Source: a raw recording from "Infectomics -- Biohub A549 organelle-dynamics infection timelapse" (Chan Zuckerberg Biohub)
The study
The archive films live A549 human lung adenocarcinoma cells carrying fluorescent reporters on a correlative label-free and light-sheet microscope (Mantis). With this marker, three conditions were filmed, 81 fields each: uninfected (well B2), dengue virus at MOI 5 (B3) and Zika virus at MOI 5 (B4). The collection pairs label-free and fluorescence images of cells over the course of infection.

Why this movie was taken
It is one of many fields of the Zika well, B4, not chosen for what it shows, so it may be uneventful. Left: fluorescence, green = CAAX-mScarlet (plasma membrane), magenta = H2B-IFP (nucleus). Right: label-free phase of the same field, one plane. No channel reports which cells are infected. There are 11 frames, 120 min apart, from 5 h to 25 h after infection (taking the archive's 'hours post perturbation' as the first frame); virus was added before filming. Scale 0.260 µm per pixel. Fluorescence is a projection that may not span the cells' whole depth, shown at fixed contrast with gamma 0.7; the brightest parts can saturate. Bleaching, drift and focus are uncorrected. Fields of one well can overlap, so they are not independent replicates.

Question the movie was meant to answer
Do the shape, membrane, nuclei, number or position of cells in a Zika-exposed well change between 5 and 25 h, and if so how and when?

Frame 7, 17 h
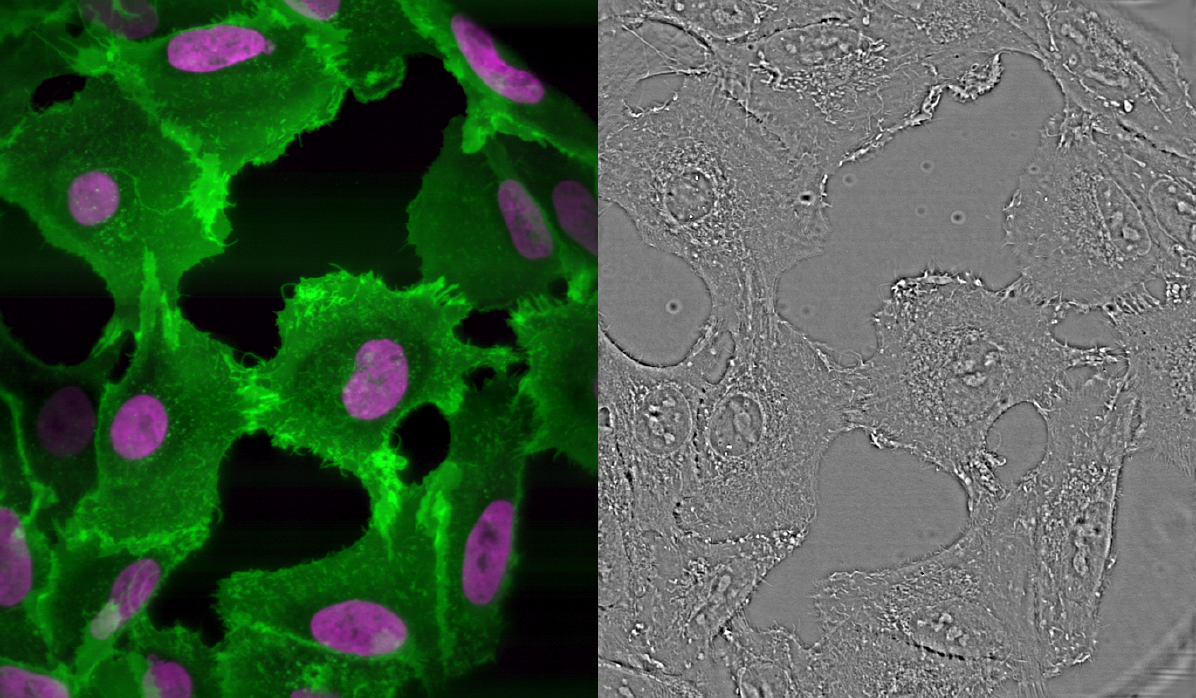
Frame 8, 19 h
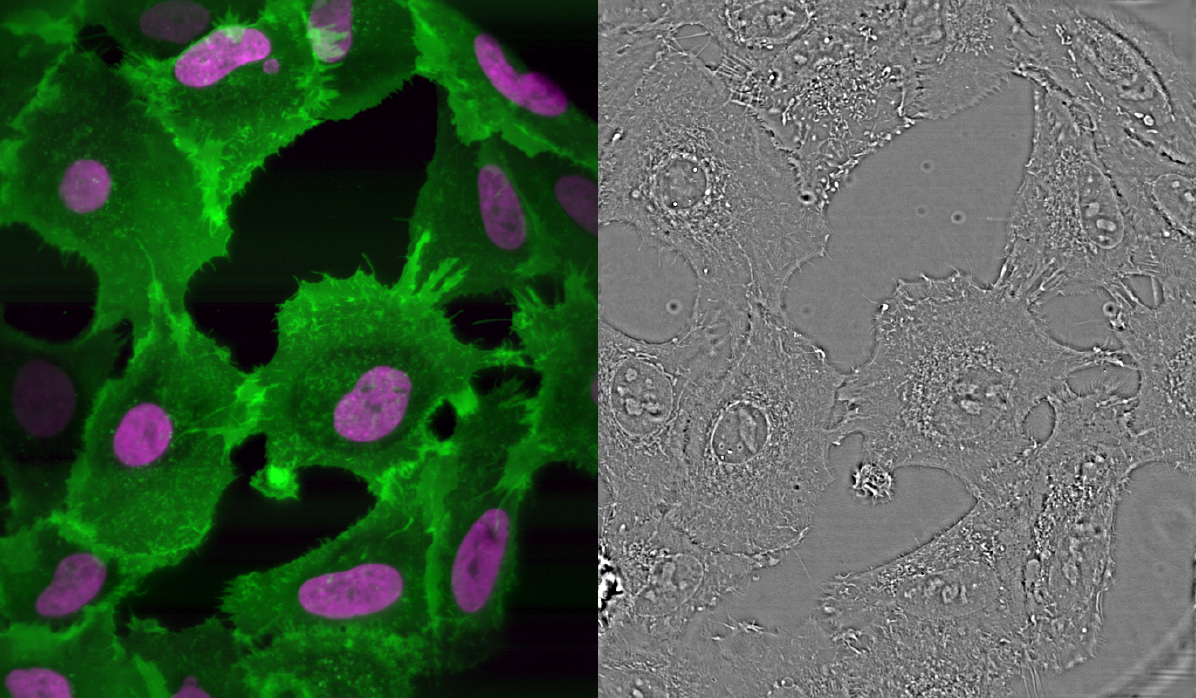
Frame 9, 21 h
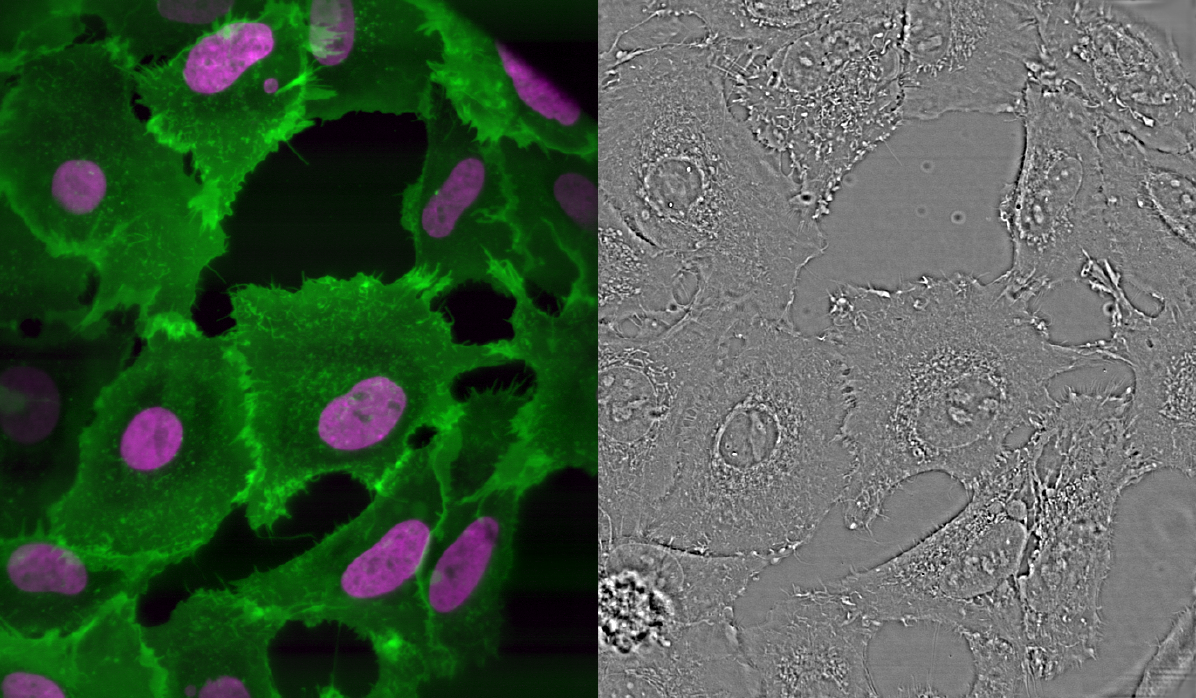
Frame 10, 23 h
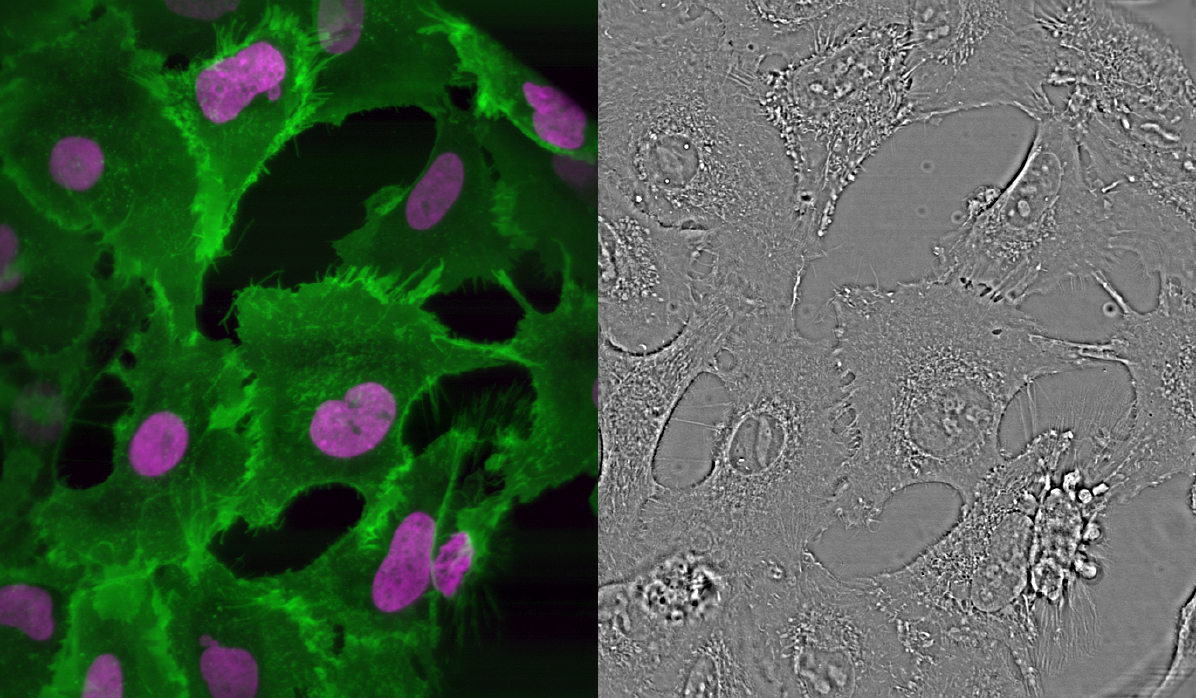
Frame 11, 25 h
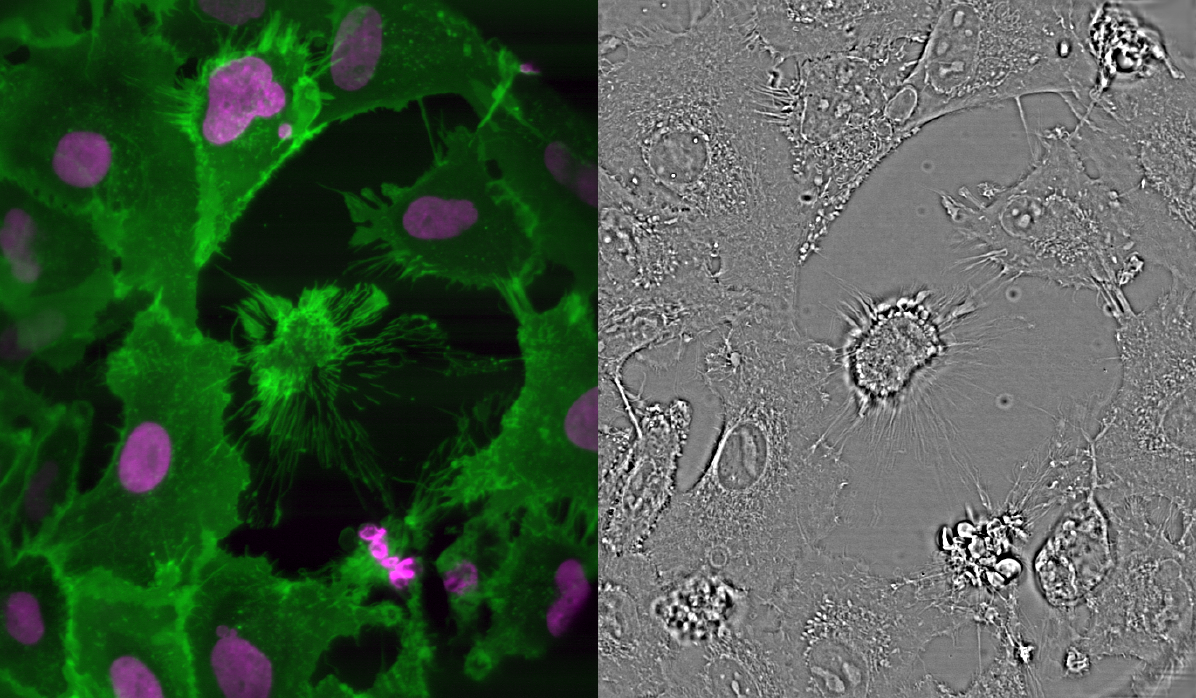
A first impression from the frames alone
Two adjacent cells collapse within about four hours with different nuclear outcomes, and the later one is more advanced. Seen: at 23 h the right-hand cell has contracted and blebbed over a shrunken, coarse nucleus while its partner is spread with a smooth nucleus. At 25 h, by position, the partner's H2B is a chain of very bright beads and hollow rings under clustered blebs. The cell that contracted first is an oval, rough body with a small, dim, uneven H2B remnant. Known: bright beads and rings fit apoptotic chromatin condensation. A shrunken, fading nucleus without fragments fits slower or non-apoptotic death, or a nucleus lifted out of the projection. Inference: the neighbours may be using different death programmes or kinetics, which could reflect different infection stages. A swap of position is a simpler alternative.

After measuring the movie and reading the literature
Neighbouring dying cells, probably caught at different stages
Two touching cells in a Zika-exposed dish collapsed within about four hours of each other, and their different-looking nuclei at the last frame are more simply read as earlier and later moments of one kind of death, partly exaggerated by limited imaging depth, than as two kinds of death.

The decisive tests, full-depth stacks, caspase and membrane-integrity reporters and faster frames, do not exist for this movie. What follows separates what is seen in one pair of cells from what is inferred.

Seen: at 21 h both neighbours are flat with smooth nuclei. By 23 h the right cell has pulled in, leaving retraction fibres and blebs over a coarse nucleus of 132 µm², less than half its earlier area, while its partner is still spread. By 25 h the left body is a blebbing cluster with saturated histone beads and rings, and the right is an oval, rough body with a dim 82 µm² remnant. Most live nuclei measured held their brightness over that interval and one fell by about a quarter, so general fading cannot explain it. Order and the off-centre nucleus argue against a swap without excluding it.

The proposed meaning, two death programmes or a later cell that has overtaken the earlier one, is not needed. In another Zika field one dying body showed both appearances in succession: blebs and bright beads at 21 h, an oval rough body with a dim 84 µm² remnant at 23 h, no detectable nucleus at 25 h. Altogether 4 of 5 bodies followed in two other fields went from bright beads to faint or absent histone in 2-6 h. The right cell may therefore have passed, unseen in the 2 h gap, through the state that its partner now shows, so the ordering in the title is probably reversed.

Against this reading: only 1 of the 4 took the same oval, dim form; the other three stayed clumpy; the fifth body was still brightly beaded 2 h after its first bright fragments; and the right cell itself was never seen with beads. I therefore put it at about 70%, not higher.

The projection may contribute. The central cell rounds at 25 h and loses nearly all histone signal although its body is plainly there, which fits a nucleus rising out of the projected range. Loss of signal alone therefore shows neither chromatin loss nor non-apoptotic death. Lifting, leakage and histone degradation cannot be separated here.

Untested: apoptosis as such, infection of either cell, and influence of one death on the other. No infected-versus-control claim is made: two uninfected fields were viewed coarsely and the survey was not specific.

The record has no paper. Apoptosis of Zika-infected A549 and mixed apoptosis with secondary necrosis in one culture are published. What is left is one anecdotal pair, real but ordinary.

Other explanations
1. Genuinely different programmes (apoptosis left; necrotic or other right), about 12%. For: the oval body with dim, unfragmented chromatin; only 1 of 4 fading bodies elsewhere had this form. Against: the right cell blebbed at 23 h, and that one precedent had been brightly beaded 2 h before. Secondary necrosis after apoptosis would look the same.
2. Depth alone (right nucleus equally condensed but lifted) is included in the best explanation and not separable. For: central cell. Against: the remnant is sharp and coarse and its area shrank.
3. Swap or misidentification, about 10%. For: 2 h sampling; the 23 h blebby body would lead naturally to the bead cluster, and the oval one would be the left cell. Against: unchanged order and matching off-centre nucleus. It would again leave one sequence, not two programmes.
4. Right cell mitotic, about 5%. For: rounding with retraction fibres; mitotic cells elsewhere look oval. Against: shrunken irregular nucleus with blebs, and dim chromatin.
5. Different infection stages, or one death triggering the other: untestable here; no infection marker. Remaining about 3% is for causes not listed.

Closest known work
Nearest: PMC5253725 (opened, passages): real-time single-cell separation of apoptosis, primary and secondary necrosis in one culture. Same: mixed and successive death states, cell by cell. Differs: caspase reporter cells, no virus.
PMC6912272 (opened, passages): Zika-infected A549 die by apoptosis. Differs: population and fixed assays, mostly from 48 h, with about 10% of infected cells entering apoptosis at 24 h for MR766. The strain in this movie is not stated.
PMC7349056 (opened, passages): shrinkage, blebbing, PARP cleavage and caspase-3/7 activity in Zika-infected RIG-I-knockout A549. Differs: low MOI, 4-6 days, wild type largely spared.
PMC9022797 (opened, passages): concomitant apoptosis and pyroptosis in Zika-infected macrophages. Differs: cell type, no paired neighbours.
PMC8007970 (abstract only): RIPK3-dependent necroptosis in Zika-infected astrocytes.
PMC9047449 (abstract only): label-free phase dynamics of apoptosis and necrosis.
Left as new: only this one anecdotal pair; no new principle.

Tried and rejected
Automatic phase-roughness survey to count deaths in six movies: rejected, because it also picks up mitotic cells, debris and cell edges; no death-rate or infected-versus-control claim is made. Global fluorescence registration as drift: rejected, because cells move. A plain threshold at 23 h merged the touching nuclei; replaced by watershed. General bleaching as the cause: rejected. Swap, mitosis and a second programme: judged less likely, not excluded.

